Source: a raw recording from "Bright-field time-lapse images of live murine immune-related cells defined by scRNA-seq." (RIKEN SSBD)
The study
Single live mouse cells were filmed in bright field, then isolated by an automated cell picker and profiled by single-cell RNA sequencing, which gave each cell its type. One set covers three cell lines (T cell, leukemia, hematopoietic progenitor); the other covers primary blood CD4+ T, CD8+ T and B cells.

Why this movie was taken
It is one of many single-cell recordings collected to pair a live cell's appearance with its sequenced type; it was not chosen for any event. This cell was typed as the hematopoietic progenitor line; the three lines were apparently imaged as a mixture (inferred from the file name). Greyscale transmitted light, no marker, Nikon Ti2-E, 20x objective, one focal plane; brightness is optical contrast and depends on focus. 30 frames, 1 min apart, 0 to 29 min. The field is a 32 x 32 µm crop, enlarged 4x to 400 x 400 px (0.08 µm per pixel as shown), so fine detail is limited by the original 0.32 µm pixels. Contrast is fixed; no frames were dropped or averaged. The crop appears re-centred on the cell in each frame (inferred), so travel cannot be read. No treatment or stimulus is recorded; medium, temperature and substrate are unknown.

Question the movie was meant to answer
What do the outline, size and internal texture of this cell look like over 29 min, and do they change?

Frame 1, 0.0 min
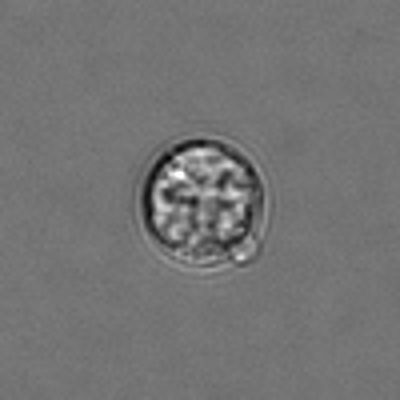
This is a single mouse hematopoietic progenitor from an unnamed line; such lines usually grow in suspension, with a large nucleus in a modest rim of cytoplasm, packed with mitochondria and vesicles. Unattached cells round up because a contractile actin-myosin cortex under the membrane works against internal pressure, with no adhesions to spread them. Rounding is not fixed, though: sister cells of this line, filmed the same way, often elongate and push out lobes. Where the cortex weakens or detaches, pressure can push out a bleb; where actin polymerises locally, the cell can extend a ruffle or lobe. No treatment is recorded, so the movie probes resting behaviour: whether outline, size and internal texture hold steady over 29 min, in a cell whose type was later read from its RNA.

At the start the cell is nearly spherical and about 9.5–10 µm across, with a smooth, continuous edge that suggests an intact, tensioned cortex. Its interior is coarsely mottled by material of differing refractive index, probably organelles and nuclear contours, but without a marker the nucleus cannot be outlined with confidence. The one break in symmetry is a lobe about 2 µm wide at the lower right margin, beside a paler strip of periphery. It could be a bleb, a small actin-driven protrusion, or an attached vesicle or debris; whether it retracts, moves or persists should help separate these.

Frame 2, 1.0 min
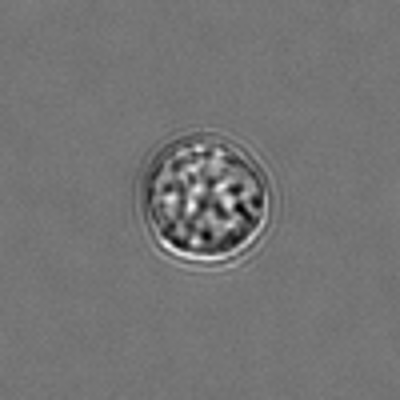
The cell no longer carries the lobe on its margin, and its edge there is now a continuous arc. Loss within a minute would be quick for a bleb but not out of range: in other cells a bleb expands for about 10–30 s, an actin cortex re-forms inside it, and myosin draws it back over 1–2 min [PMC4632591]. The lobe may already have been retracting when filming began. A small ruffle folding back would look the same. The cell may also have rolled, carrying the lobe out of the focal plane, or shed an attached particle; no detached piece is visible nearby, but one frame a minute cannot decide.

The body is still about 10 µm across, so there is no sign of appreciable swelling or shrinkage. It is slightly less round, with a flatter upper right flank meeting a blunt shoulder on the right, perhaps from uneven cortical tension. The interior now looks more finely speckled, but the rim's contrast also changed, so a focus shift or rotation could account for this without organelles having rearranged.

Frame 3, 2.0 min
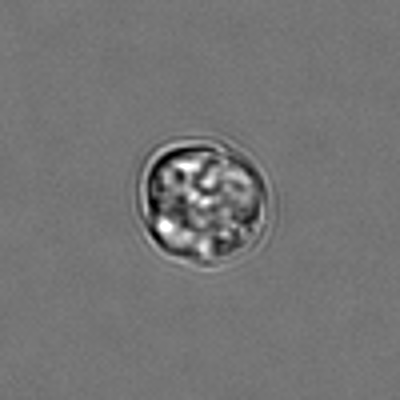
The cell's cortex now works unevenly around the margin, and the upper left flank has swelled into a broad, low bulge. This smooth cap, bordered inside by a thick dark band, stands about 0.7 µm beyond the margin on either side and ends at two dips: a notch at the upper right and a shallow hollow at the lower left, which runs into a low bulge at the bottom. Cortex yielding over the upper left while contracting at the dips could produce this. It may be a wide, shallow bleb or a pressure-driven shift of cell contents, although an irregular cell turning into a new view could also show such a profile. The lower right periphery has lost its sharp rim and looks granular; it may be a low bleb or ruffle on the flank that carried the first lobe, but a fold of surface seen through one focal plane would look similar.

The body still spans about 10 µm, so redistribution is enough to explain the bulge without swelling. The interior has become coarser, with a compact refractile spot near the lower left edge, perhaps a vesicle or lipid droplet. Nearly every internal feature and the rim contrast changed together, which favours rotation or a focus shift over organelle transport alone.

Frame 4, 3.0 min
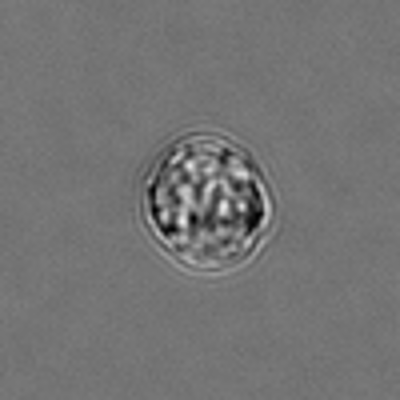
The progenitor is still reshaping its surface: it has lengthened slightly from top to bottom, to roughly 10.5–11 µm, while staying about 9.5–10 µm wide. The extra length lies in shallow caps at the two ends, where the strong rim has given way to a paler, finely textured periphery. Blunt corners on the left and right mark where the caps meet the flanks. Low, broad blebs or ruffles, formed where the cortex yields or actin pushes outward, could produce this, but so could a tilted, uneven cell seen in a new orientation.

The upper right notch and lower left hollow have gone, and a new indentation sits below the right shoulder, so these contours last about a minute or less. One projected outline cannot show whether volume rose; redistribution is enough to explain it. No furrow suggests division. The refractile spot can no longer be identified and the whole texture is finer, again consistent with rotation or refocusing.

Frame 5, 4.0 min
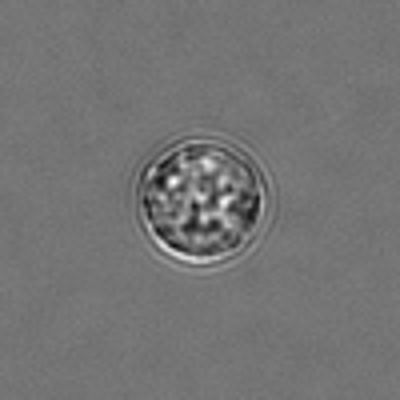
The progenitor has rounded up again, returning within a minute to a near-circle about 10 µm in both directions. The pale caps at the two ends no longer extend the outline, the indentation below the right shoulder has gone, and a sharp, continuous rim again borders the lower left and bottom. The simplest reading is that the cortex regained even tension: actin and myosin reassembling beneath low blebs would pull them in, and folding ruffles would give the same result. An elongated cell tipped toward end-on view could also look round, so rotation is not excluded.

The return to roughly the starting size argues that the earlier lengthening was a passing change of shape, not sustained swelling or growth. Only a slight corner remains on the upper left flank. The interior again shows a different pattern of coarse refractile patches that cannot be matched to those a minute ago, so organelle movement cannot be separated from rotation or refocusing.

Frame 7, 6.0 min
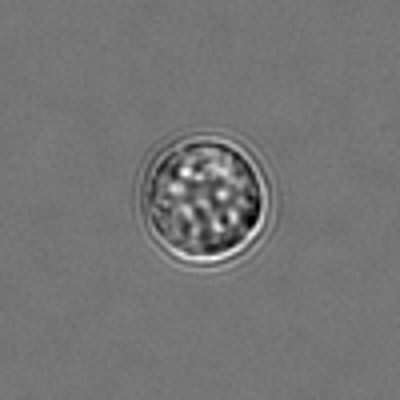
The progenitor stays round through 5 and 6 min, so its cortex is probably holding near-even tension after the earlier reshaping. At 5 min a smooth crescent, about 1 µm deep and free of the coarse mottling, lay between the granular body and the edge on the upper left flank, above the slight corner noted at 4 min. By 6 min granular contents reach close to the margin there and only a small kink remains. Membrane that lifts off its cortex fills first with clear cytosol, which would give this look, but a bleb that deep should push the outline outward, and the edge stayed within about 0.1 µm of a circle. Organelles lying back from an intact cortex, or a change of focus, therefore fit better than a bleb. The crescent also lies opposite a bright arc that has marked the lower margin at 1, 4, 5 and 6 min, as uneven illumination would produce.

The cell still measures about 10 µm across, with no sign of swelling. Its interior now shows more discrete refractile spots, but these cannot be followed individually through the changing rim contrast.

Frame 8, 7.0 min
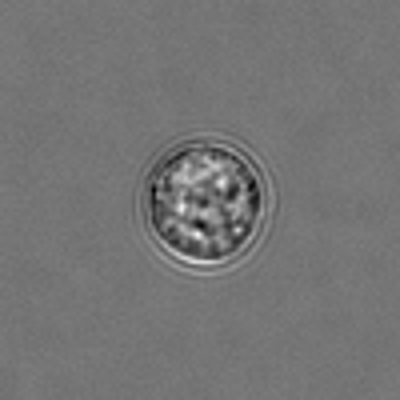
The progenitor mostly holds its rounded state, still about 10 µm across, with no new lobe, notch or marked elongation. A tensioned actin-myosin cortex balancing internal pressure would keep it this way. It looks about 0.3 µm smaller than a minute ago, but the bright rim also faded, so focus explains this more simply than water loss.

The small kink on the upper left has smoothed out. A thin, even strip, well under 1 µm deep, lies outside the granular body there and ends at a slight corner on the left. The outline does not bulge over it, so organelles held back from the cortex, or the optics of that edge, account for it better than a bleb. The right flank is a little flatter, perhaps from slightly greater tension there.

The discrete refractile spots of a minute ago have given way to a patchier texture that cannot be matched to them. Organelles may be moving, but whole-cell rotation or refocusing would explain so complete a change more simply.

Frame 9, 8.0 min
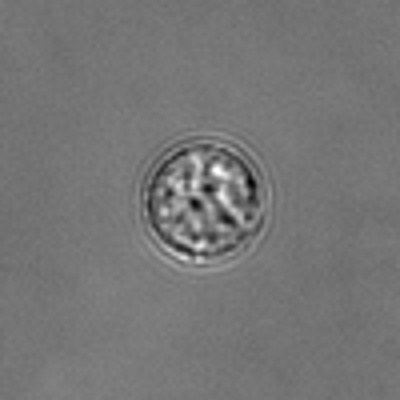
The progenitor keeps a near-circular outline, with no measurable protrusion, so its cortex still seems evenly tensioned. The thin strip on the upper left has gone and a continuous rim lies there again; since the outline had not bulged over the strip, this is more likely a change of focus or of organelle position than a bleb being drawn in. On the lower right, the rim is interrupted and granular material with a small dark spot comes right up to the edge. The outer contour there is level with the circle or about 0.1 µm inside it, so this is organelles or a slight surface fold against the membrane, not a new bleb or ruffle.

The body remains about 10 µm across, with no sign of swelling. Elongated refractile bands now cross the interior, one running toward the interrupted stretch of rim. They may be clustered organelles or nuclear folds, but because the whole pattern changed at once, rotation or a different focal plane remains the simpler explanation.

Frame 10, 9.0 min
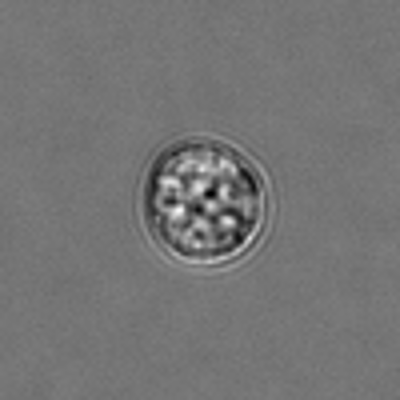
The progenitor has begun a new round of reshaping: its upper left flank bulges while its upper right flank flattens. Along the left and upper left, a smooth crescent up to about 1 µm deep separates the granular body from the edge, and the outer contour there has moved out by about 0.2–0.3 µm. An outward shift together with an organelle-poor layer fits a broad, shallow bleb, in which cytosol flows beneath membrane freed from its cortex, or a patch of cortex yielding as a whole. The flattened upper right, about 0.15 µm inside the circle and meeting a blunt right shoulder, suggests stronger contraction there. The lower right now has a smooth, continuous rim.

Two dark central spots and one to their left keep roughly the same arrangement as a minute ago, although the elongated bands have gone. The interior pattern as a whole fits a turn of only about 10°, so the cell has not spun far in plane, which favours real surface remodelling over a new viewpoint; rolling out of the plane is less well excluded. The cell is still about 10 µm across, with no sign of sustained swelling.

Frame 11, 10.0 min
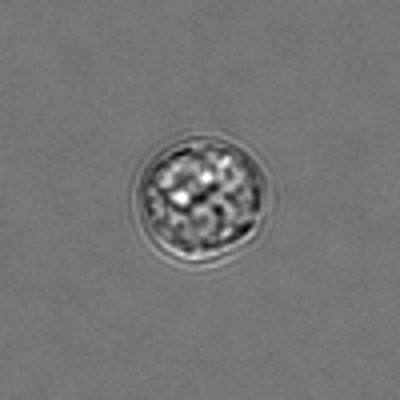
The progenitor keeps redistributing tension around its cortex. The upper right flank, flat a minute ago, has filled out into an arc, while the lower right, then smoothly curved, has flattened and meets the right side at a low corner. Stronger actomyosin contraction along the lower right could flatten it as the opposite stretch yields. The crescent on the left has largely closed, with granular contents again near the margin, so that presumed bleb was also brief. A thin, smooth strip now lies inside the upper right edge, perhaps a new shallow bleb.

Two dark central spots still lie along the same diagonal, now nearly joined. If they are the same structures, a simple in-plane roll cannot have carried the flat flank around, although tilting could. Two compact refractile spots beside them may be vesicles or lipid droplets, but could have brightened simply by entering focus. The cell remains about 10 µm across, with no sign of net swelling or shrinkage.

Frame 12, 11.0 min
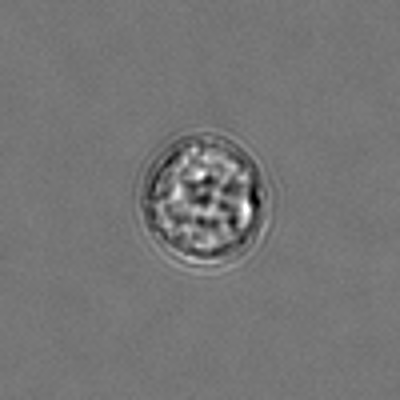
The progenitor has shifted its contracted patch from the lower right to the right side and has lengthened from top to bottom. The flattened stretch lower down has filled out again, but the right margin is drawn in by about 0.3 µm beneath a slight corner, with a dense dark band and a bright body just inside it. The cell is now about 0.9 µm longer than it is across, much like the brief elongation at 3 min. Actomyosin tightening along the right while the two ends yield could do both at once. A clear strip lies along the right and lower right edge, but because the upper part of it overlies the drawn-in margin, it looks more like organelle-poor cytoplasm at a fold than a bleb. Small kinks on the left margin suggest uneven tension there too.

The two dark central spots and a bright spot beside them seem to keep roughly their arrangement, with little turn, though the resemblance is weaker than over the previous two minutes. If they are the same structures, this favours local remodelling over rotation. The lengthening can be met by redistributing contents, with no need for swelling.

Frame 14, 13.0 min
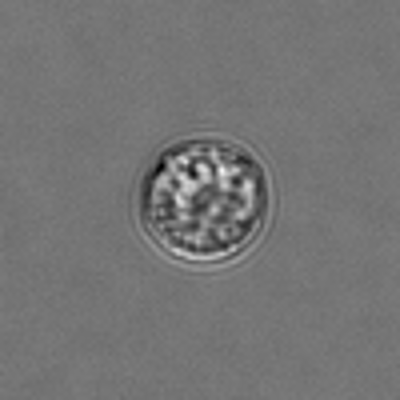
The progenitor has evened out its surface and rounded up again, as expected if cortical tension has become more uniform. The left-side kinks had gone by 12 min, and the top-to-bottom lengthening with them, while a shallow, dark indentation beside a slight corner remained on the right. By 13 min that flank was smooth, and a similar dark corner lay on the upper left. A fold or pinched patch of cortex could look like this, and the cell may have relaxed one site and contracted another; turning of the cell could also bring a different irregularity into profile.

A smooth strip up to about 1 µm deep ran along the top at 12 min and the right at 13 min. The outline stood out by 0.1 µm or so at most over it, so it gives little support for blebs. A bright arc persists along the lower margin throughout, which suggests that uneven illumination shapes part of the rim's look.

The paired central spots are no longer traceable, so organelle movement, a shift of focus and rolling out of the plane cannot be told apart. The cell still spans about 10 µm, with no sign of sustained swelling.

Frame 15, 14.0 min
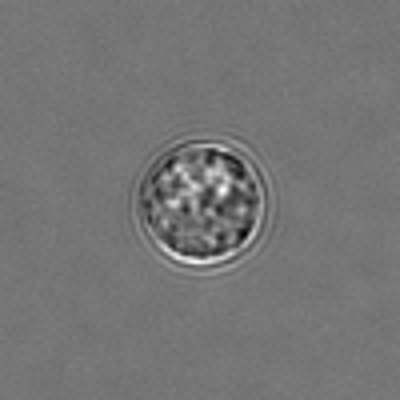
The progenitor has settled into one of its most even shapes so far, as expected when a contractile cortex pulls about equally all round. The outline is close to a circle. The sharp corner on the upper left has softened, although some dark material still lies under that flank. The smooth strip along the right has closed, with granular contents now close to the edge. Actin and myosin rebuilding a cortex under a shallow bleb would draw it in like this within a minute.

The bright rim, confined to the lower margin at 13 min, now runs up the right side and over the top. A focus shift or a slight tilt could do this, so the strip's closure may be partly optical. Dark patches beneath the upper and lower right edge could be organelle-poor cytoplasm or shallow folds, but the whole texture changed again and none can be traced back. The cell remains about 10 µm across, with no sign of net swelling or shrinkage.

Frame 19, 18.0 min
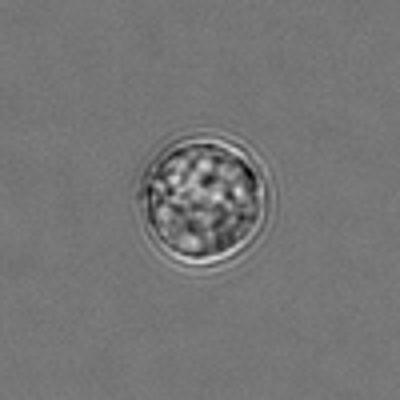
The progenitor keeps its size and near-round form while its cortex goes on making small, short-lived adjustments. By 16 min the top had drawn up into a blunt, low cap between slightly flattened flanks, and at 17 min the cap's corners had softened but the cell was still up to 0.5 µm longer than it was across. Patches of cortex yielding at the ends while the flanks held tension would do this. Now that lengthening has eased, the upper right flank is flatter, and the left margin is broken by a small notch with a faint dark speck just outside it. That could be a tiny bleb or ruffle, or a particle touching the surface; one frame cannot say.

The even shape at 14 min was therefore a pause, not a lasting settling. Diameter stays about 10 µm, with no sign of sustained swelling, shrinkage or division. Elongated refractile bodies near the centre at 16 and 17 min, perhaps clustered organelles, are no longer recognisable. Because the rest of the texture changed with them, rotation or refocusing remains as likely as organelle transport.

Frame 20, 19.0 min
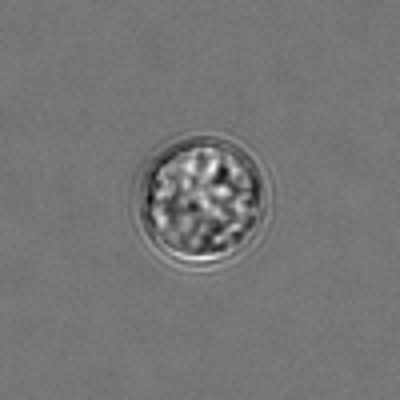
The progenitor has smoothed its margin again, as expected if actomyosin tension evened out after a brief local imbalance. The left notch has closed and the flattened upper right flank has filled out into an arc, leaving one of the most even outlines so far. Only a faint smudge remains by the left edge, slightly lower than the speck at 18 min, so a tiny retracting protrusion and a particle touching the surface are both still possible.

A smooth, organelle-poor strip up to about 1 µm deep now caps the cell from upper left to upper right. The outer contour does not bulge over it, so it is unlikely to be a bleb. It lies opposite a bright arc on the lower margin, much as at 13 min, and that arc has kept its place while the texture turned over. Uneven illumination combined with focus explains the pairing more simply than a tilted cell, which would not be expected to hold one bearing.

The interior shows sharper refractile bodies, perhaps organelles entering focus. The cell still measures about 10 µm, with no sign of net swelling or shrinkage.

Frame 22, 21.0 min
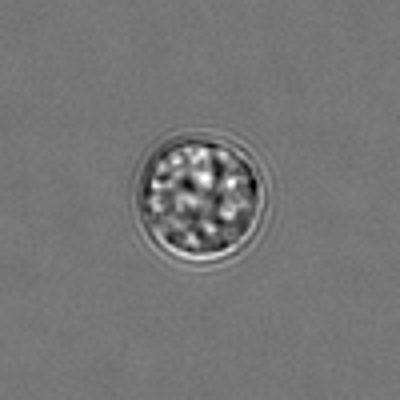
The progenitor stayed round and briefly drew in one small patch of its left flank, which suggests its cortex still makes local adjustments while overall tension holds. At 20 min the left margin had a shallow nick, under 0.2 µm deep, with a dense dark spot just inside, near where the notch and speck lay at 18 min. By 21 min that edge was continuous again. A short-lived local contraction, or a small fold or ruffle relaxing, could do this; return to the same flank hints at one unsettled patch.

The organelle-poor strip over the top gave way to a bright rim at 20 min, then reappeared, thinner, on the upper left. The outline hardly moved with it, so I would not count this as a bleb retracting and re-forming.

Two dark spots near the centre kept a similar arrangement from 19 to 20 min. By 21 min a similar pair lies higher in the cell and turned clockwise by about 30°, and the surrounding texture fits the same turn. The cell therefore probably rolled a little in plane during that minute, and part of its interior moved as one body, without individual organelles scattering. The left nick may have been carried round with it. The cell remains about 10 µm across, without net swelling or shrinkage.

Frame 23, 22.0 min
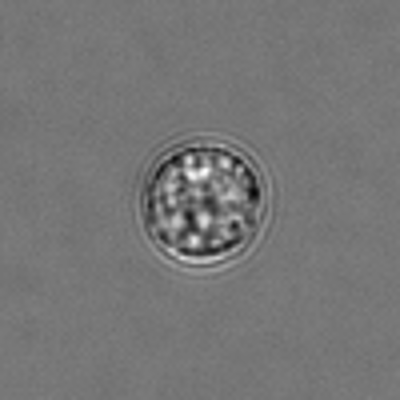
The progenitor holds its round form and size, with only a slight loss of evenness along its lower right flank. That flank has flattened by about 0.2 µm below a dense dark spot on the right margin, and the dark boundary there is broken, with granular material reaching the edge. A local difference in cortical tension or a shallow fold could do this, but the change is small and the bright rim faded there too, so focus may contribute.

The thin strip on the upper left has closed without the outline drawing in, so organelles coming up to the cortex or a focus change explain it better than a retracting bleb. The bright arc on the lower margin again keeps its place and says little about the cell.

A similar dark spot lay on the right margin at 21 min. If it is the same structure, the cell turned little in plane, but the rest of the texture cannot be matched. A small dark spot with a bright surround near the lower right may be a vesicle newly in focus. Diameter remains about 10 µm.

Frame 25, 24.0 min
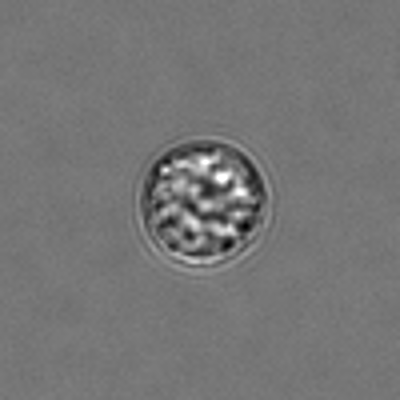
The progenitor keeps its overall volume while its lower right flank stays slightly unsettled, probably because the cortex there is folded or under uneven tension. The flattening seen at 22 min became a small step by 23 min, where a thick dark band along the right margin ended abruptly above a slightly recessed edge. By 24 min the step had softened to a faint corner, with two dense spots just inside the margin below it. Irregularity in the same area for about two minutes makes real surface relief somewhat more likely than I allowed at 22 min, though a tilting cell could also shift its apparent contours.

An organelle-poor strip now lies along the top and both upper flanks, opposite the bright lower arc. The dark boundary looks wider than at 22 min, but the outer ring has hardly changed, so focus or tilt explains this better than swelling or a broad bleb. The coarser, banded interior may reflect the same shift; organelle movement cannot be separated from it.

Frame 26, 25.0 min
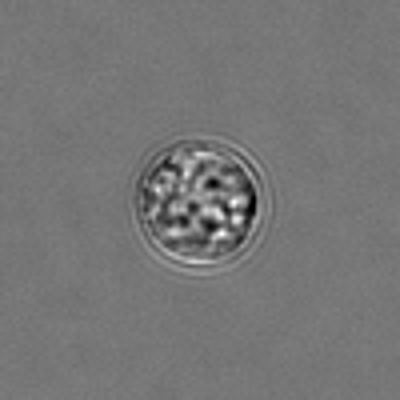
The progenitor has evened out its lower right flank, but its top has now flattened by about 0.2 µm, leaving it some 0.4 µm wider than it is tall. Tension in its cortex has therefore been redistributed and is not yet balanced: the upper margin may be contracting as the sides yield. The faint lower right corner is now a continuous arc, and the two dense spots just inside it can no longer be identified. The cortex may have unfolded there, or the cell may have turned that patch out of profile.

A dense dark crescent, roughly 2–3 µm long, now lies against the right margin without denting the outline. It could be a shallow fold or organelle-poor cytoplasm pressed against the cortex, but defocus could also deepen it.

The organelle-poor strip over the top has given way to a bright rim on the upper right and granular material nearer the edge. The cell looks about 0.3 µm larger overall as the rim brightens, which focus would produce; a retracting bleb would have drawn the edge in. The interior has changed from bands to discrete spots, so organelle transport still cannot be isolated.

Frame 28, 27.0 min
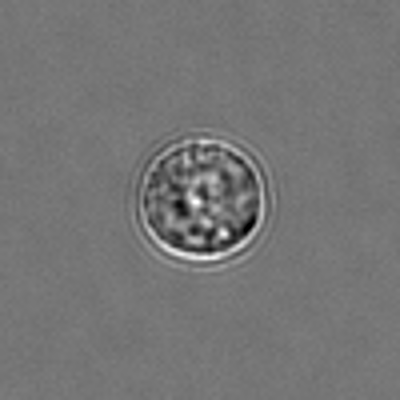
The progenitor stays near-round with a smooth, almost unbroken margin, so its cortical tension seems close to balanced, though not perfectly. At 26 min the cell was about 0.4 µm taller than wide, with a flatter right side; by 27 min it is about 0.3 µm wider than tall. It shows no lobe or notch. It looks about 0.3 µm larger than a minute ago, but the bright rim has strengthened nearly all the way round, so focus is the likelier cause and may also exaggerate the evenness; its span remains near 10 µm.

The dark crescent on the right margin faded by 26 min as another dark band appeared on the lower right, which is dense and compact by 27 min. A shallow fold or organelle-poor cytoplasm under the cortex could look like this. A dark spot left of centre, with a bright one beside it, stays in nearly the same place from 26 to 27 min. If they are the same structures, the cell barely turned over that minute, so the lower right band probably strengthened locally or came into focus. The finer texture cannot be traced, so organelle transport remains unresolved.

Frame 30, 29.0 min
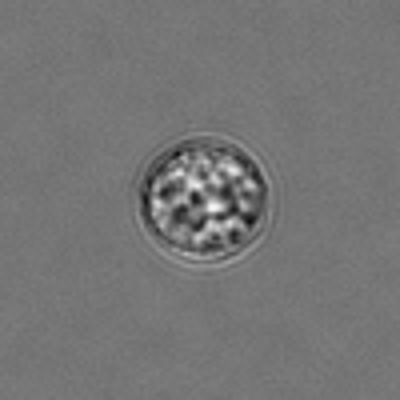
The progenitor ends the recording intact and near-round, still making small local adjustments at its surface. The smooth margin at 27 min gave way by 28 min to slightly straighter lower flanks meeting at a blunt base. The cell did not turn appreciably over that minute: its dark spot left of centre and much of the surrounding texture kept their places, the closest match between any two frames. The change of outline is therefore probably real reshaping, from uneven cortical tension. At 29 min a corner about 0.2 µm proud stands on the right above a flattened lower right flank. A dark patch stays under that flank from 27 to 29 min, weakening at 28 min, so a fold or organelle-poor pocket is plausible, but the rest of the interior no longer matches at 29 min.

By 29 min the bright rim has faded, an organelle-poor strip borders the top and left, and the cell looks about 0.6 µm smaller than at 27 min. Apparent size has followed rim brightness in this way throughout, so focus explains it better than water loss.

Over 29 min, the cell kept a span near 10 µm apart from brief reshaping in the first 3 min and at 9–11 min, and showed no division or sustained spreading. Its outline changed subtly and reversibly. Its texture mostly turned over within one or two minutes, and organelle transport could not be separated from rolling or focus.

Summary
This hematopoietic progenitor behaves as an unattached, near-spherical cell. Its roundness probably reflects a contractile actin-myosin cortex balanced against internal pressure, although no marker shows the cortex here. Where that balance fails locally, membrane can bleb or ruffle and then be drawn back. Reshaping came in two main bouts. At 0 min the cell carried a lobe about 2 µm wide at its lower right margin, gone by 1 min; at 2 min its upper left flank bulged by about 0.7 µm between two dips; at 3 min it was about 0.9 µm longer than wide; by 4 min it had rounded up. At 9 min the upper left bulged by 0.2–0.3 µm, at 10 min the lower right flattened, and at 11 min the right side was drawn in by about 0.3 µm while the cell again became about 0.9 µm longer than wide. Later changes were smaller: a slight lengthening at 16–17 min, left-side nicks at 18 and 20 min, an unsettled lower right flank at 22–24 min, a flattened top at 25 min and a corner at 29 min. The most even outlines came at 14–15 and 19 min. Most smooth peripheral crescents, including that at 5 min, did not push the outline outward and are probably not blebs; the one at 9 min did. The cell neither divided nor spread.

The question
The movie answers this partly. For outline and size the answer is fairly clear: the cell stays near-round and about 10 µm across, with small, reversible departures in shape, clearest at 0–3 and 9–11 min. Many later ones are under one original pixel (0.32 µm) and so are only suggestive. Apparent diameter varies by a few per cent with the brightness of the rim and has no trend, so focus, not swelling, probably drives it; one focal plane cannot measure volume. The bright lower arc keeps its place almost throughout and is best read as uneven illumination. Internal texture stays coarsely mottled and mostly turns over within one or two minutes. Some neighbouring frames do match, at 8–10, 20–21 and 27–28 min, with small in-plane turns. Whether organelles moved is not answered, because rolling and focus could produce the same changes, and the nucleus cannot be identified.

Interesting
1. Shape changes cluster in two bouts, 0–3 and 9–11 min, with quieter spells between and after. The second bout argues against settling after handling as the whole cause. In it the interior turned little in plane, so real cortical remodelling is likely. Confidence is moderate in the timing, low in the cause. Filming many cells from a recorded time after plating, with and without a myosin II inhibitor such as blebbistatin, would test this.

2. This cell is quiet for its line. Three other progenitors filmed the same way were less round, with median length-to-width ratios of about 1.1–1.2 against 1.06 here and peaks of at least 1.3, and pushed out lobes throughout the half hour. Cell cycle stage or health might set this, but four cells cannot say. Confidence in the difference is moderate. Cell cycle reporters with the same outline measurement across the whole set would help.

3. The lower right flank is irregular repeatedly (0, 3, 10, 22–24 and 29 min), with a dark patch under it at 27–29 min. This could mark a lasting weak or polarised cortical patch, but a rolling cell could present different patches there. Confidence is low. Live F-actin and membrane labels, plus a surface bead to report rotation, imaged in 3D every few seconds, would decide.

4. Between 20 and 21 min the central texture seems to turn clockwise by about 30° as one body, and at 27–28 min it barely moves. The interior may thus hold together for a minute or so while the cell rolls. Confidence is low to moderate. Faster z-stacks with nuclear and mitochondrial dyes, with and without ATP depletion, could separate rolling from active stirring.

